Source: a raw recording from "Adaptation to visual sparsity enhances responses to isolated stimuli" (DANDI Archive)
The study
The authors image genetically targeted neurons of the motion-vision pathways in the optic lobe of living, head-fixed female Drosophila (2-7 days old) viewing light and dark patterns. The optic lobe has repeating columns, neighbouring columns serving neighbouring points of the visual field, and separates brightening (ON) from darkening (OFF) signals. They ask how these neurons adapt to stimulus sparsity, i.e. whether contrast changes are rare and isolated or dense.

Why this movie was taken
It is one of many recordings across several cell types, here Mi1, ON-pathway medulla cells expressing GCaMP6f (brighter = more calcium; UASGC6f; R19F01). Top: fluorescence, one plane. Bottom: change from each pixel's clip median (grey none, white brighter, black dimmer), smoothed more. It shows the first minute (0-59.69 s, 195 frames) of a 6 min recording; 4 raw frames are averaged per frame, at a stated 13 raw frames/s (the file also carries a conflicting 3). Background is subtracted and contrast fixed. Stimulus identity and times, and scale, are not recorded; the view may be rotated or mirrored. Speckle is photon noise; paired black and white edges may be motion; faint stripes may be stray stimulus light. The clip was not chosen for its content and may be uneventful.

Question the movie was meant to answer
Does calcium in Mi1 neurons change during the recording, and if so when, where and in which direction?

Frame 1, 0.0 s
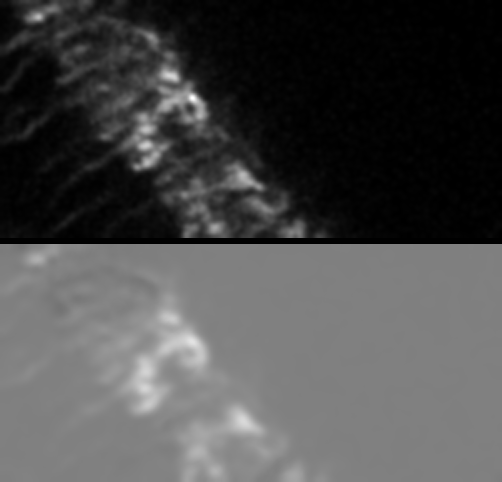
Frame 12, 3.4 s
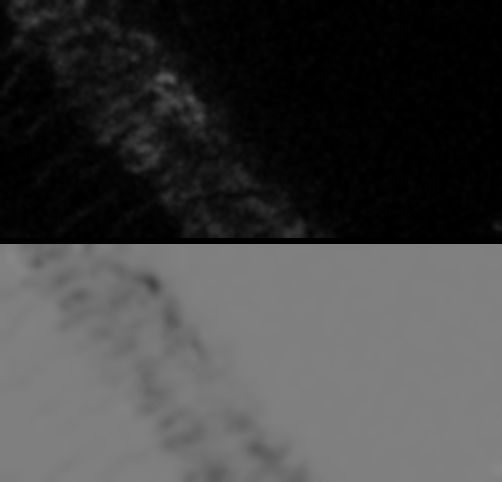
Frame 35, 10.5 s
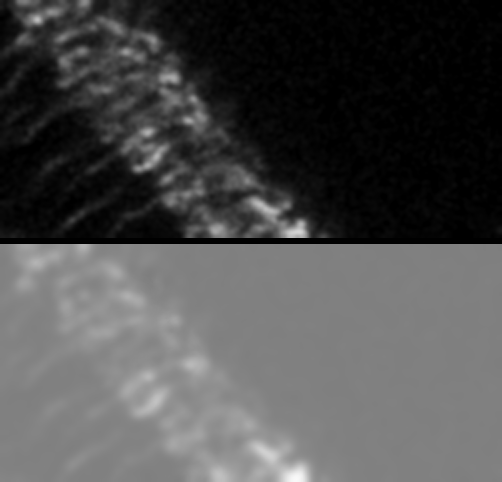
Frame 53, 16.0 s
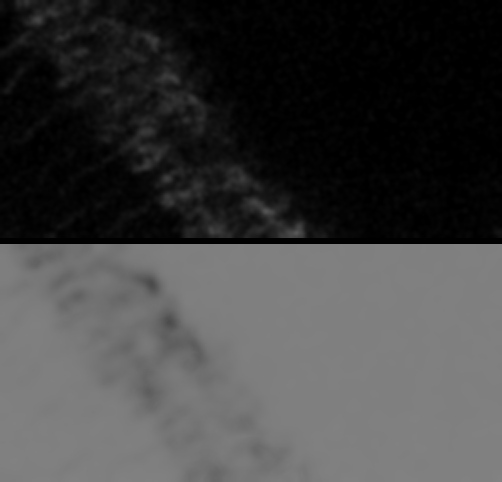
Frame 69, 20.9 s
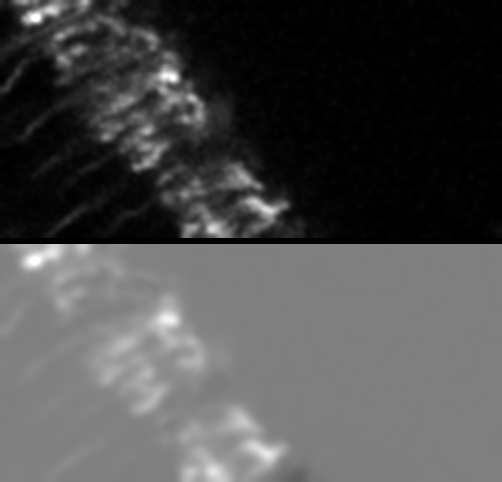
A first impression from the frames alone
The patchy activity map at the start returns about 20 s later and is almost complementary to the flash map. Seen: at 0.0 s the upper-end spot, middle clusters and lower cluster stand above their medians, while the arched upper arbors and extreme lower terminal do not. Nearly the same map returns at 20.3-22.2 s, with the extreme lower terminal below its median. Part of it recurs at 52.6 s. In the 2 s pulses the ranking differs: the extreme lower terminal is among the strongest and the arched arbors join. The notes treat the first frame as a start-up transient and 18-26 s as separate local brightenings. Inference: one stationary pattern may recur, and raised and low groups alternating along the band are what a still pattern of bright and dark stripes would give. A fixed difference between columns in tonic and transient drive, revealed under steady mean light, could also do it.

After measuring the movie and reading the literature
Fly light-detecting cells return to a patchy pattern
In one fly, Mi1 cells of the visual brain showed a similar uneven activity pattern at the start of the recording and again about 20 seconds later, probably while the screen was steady, and on average that pattern was unrelated to, not the reverse of, their pattern during bright flashes.

Mi1 cells signal brightening, one per column of the visual field. The first reader noticed that the uneven activity of the first frame comes back about 20 s later, and suggested it is nearly the inverse of the flash map. Three tests could not be run: there is no stimulus log, no other Mi1 movie covers this minute, and five of six minutes are missing. Everything below is one fly and one clear return.

The return is real in the pixels. Frame 1 matches 20.2-24.4 s at r = 0.67-0.74 whether the band is cut into 20 or 120 regions; 50-52 of 60 regions agree in being above or below the median; and 0 of 140 equal-length windows elsewhere do as well. Smooth random maps do so in at most 0.02% of draws. It is not unique: some single frames reach 0.67, and two other epoch pairs resemble each other more. A single plane, with four raw frames averaged, could not create it, though the averaging may blur frame 1 with the next event.

The inversion is not supported. The mean flash map is reliable but unrelated to the recurring map. Pulse by pulse, 1 of 7 is moderately inverted (r = -0.51) and 1 of 7 moderately alike (0.48). The extreme lower terminal and arched arbors do rank higher in flashes, a local contrast.

The cause is inferred. A Tm2 (darkening-sensitive) recording from another fly shows a matching sequence of flashes and waves. Its background noise, which follows stray screen light, is similar in frame 1 and at 18.5-24.5 s and lower at 0.9-3.5 s, though with overlap and few frames. Tm2 is near baseline in frame 1 and flat in 24 of 24 band bins during the Mi1 plateau, where new dark stripes should have excited it. The simplest reading is a standing state under a steady, probably grey screen, lost in darkness and regained over about 2 s to uneven levels.

Against it: later presumed steady periods are weaker and match the plateau poorly (r = 0.14-0.42), so this is not a fixed property of columns; in the Mi1 movie stray light cannot tell grey from black; and a brief rise at 0.3 s is unexplained.

The nearest paper opened, PMC13211874, already shows sustained Mi1 calcium under light; luminance-sustained inputs (PMC8967382) and column-to-column heterogeneity in Tm9 (PMC10882054) are also known. What is left as new is the clustered map, its one return, and its independence from mean flash responsiveness. I could not open the source paper. This is a modest new case of known behaviour.

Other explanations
1. Repeated still image of bright and dark stripes. For: alternating raised and low groups; Mi1 is an ON cell. Against: Tm2 shows no onset response at 18-25 s in 24 of 24 band bins (dF/F 0-0.15), although new dark bars should drive an OFF cell; Mi1 rises over about 2 s. Assumes both flies saw the same stimulus. About 12%.

2. Spontaneous, state-dependent or wiring-shaped fluctuation, repetition partly chance. For: later maps differ; one fly, one return; some other frames and epoch pairs match as well. Against: surrogates and 0 of 140 windows. About 14%.

3. Artefact of start-up, motion, focus or display. Against: small shifts; at most 0.25% of panel pixels at display maximum; normal first-frame background; raw and scaled maps agree. Projection is not involved (single plane). Averaging 4 raw frames (0.31 s) could blur frame 1 with the start of the next event but cannot create a return 20 s later. Excerpting 1 of 6 min limits how often the map can be said to recur. The median-subtracted panel exaggerates contrasts, so I used range- and SD-scaled maps instead. Slow z drift not excluded. About 5%.

4. A slow stimulus invisible to Tm2, or different protocols in the two flies. For: gradual, local rise. Against: shared flash times, wave directions and, roughly, wave times. About 4%.

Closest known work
Nearest: PMC13211874 (opened at passages). Mi1 GCaMP6f gives a transient at light onset decaying to a sustained plateau, and returns to baseline at light offset. Same: sustained Mi1 calcium under light, lost in darkness. Left as new, if real: a clustered map of that standing level across the band that returns once and is unrelated on average to flash responsiveness; the passages I read give no such map.
PMC8967382 (opened at passages): L1, a main Mi1 input, and L3, which also contacts Mi1, carry sustained luminance signals; L2 is transient. Same: a plausible source. Differs: not Mi1 calcium, no spatial patchiness.
PMC10882054 (opened at passages): physiological and wiring heterogeneity across columns in Tm9, with no apparent spatial organisation of variable inputs. Same: same-type cells differ. Differs: Tm9, not tonic-level maps.

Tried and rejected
- First registration script failed on an unsupported argument; redone.
- Complementarity to the flash map: mean correlations near zero; only 1 of 7 pulses moderately inverted.
- Fixed onset sequence across columns: latencies at 18-24 vs 49-54 s correlate 0.17; latency vs frame-1 level r = 0.04.
- Permanently fixed map in all presumed steady periods: r = 0.14-0.42 with the plateau.
- Frame 2 as a flash-like increment: increment vs flash map -0.02, vs frame 1 -0.59.
- Stray light in the Mi1 movie as a grey-versus-black monitor: only the bright flashes stand out.
- Other Mi1 movies as replicates: wrong part of the recording.

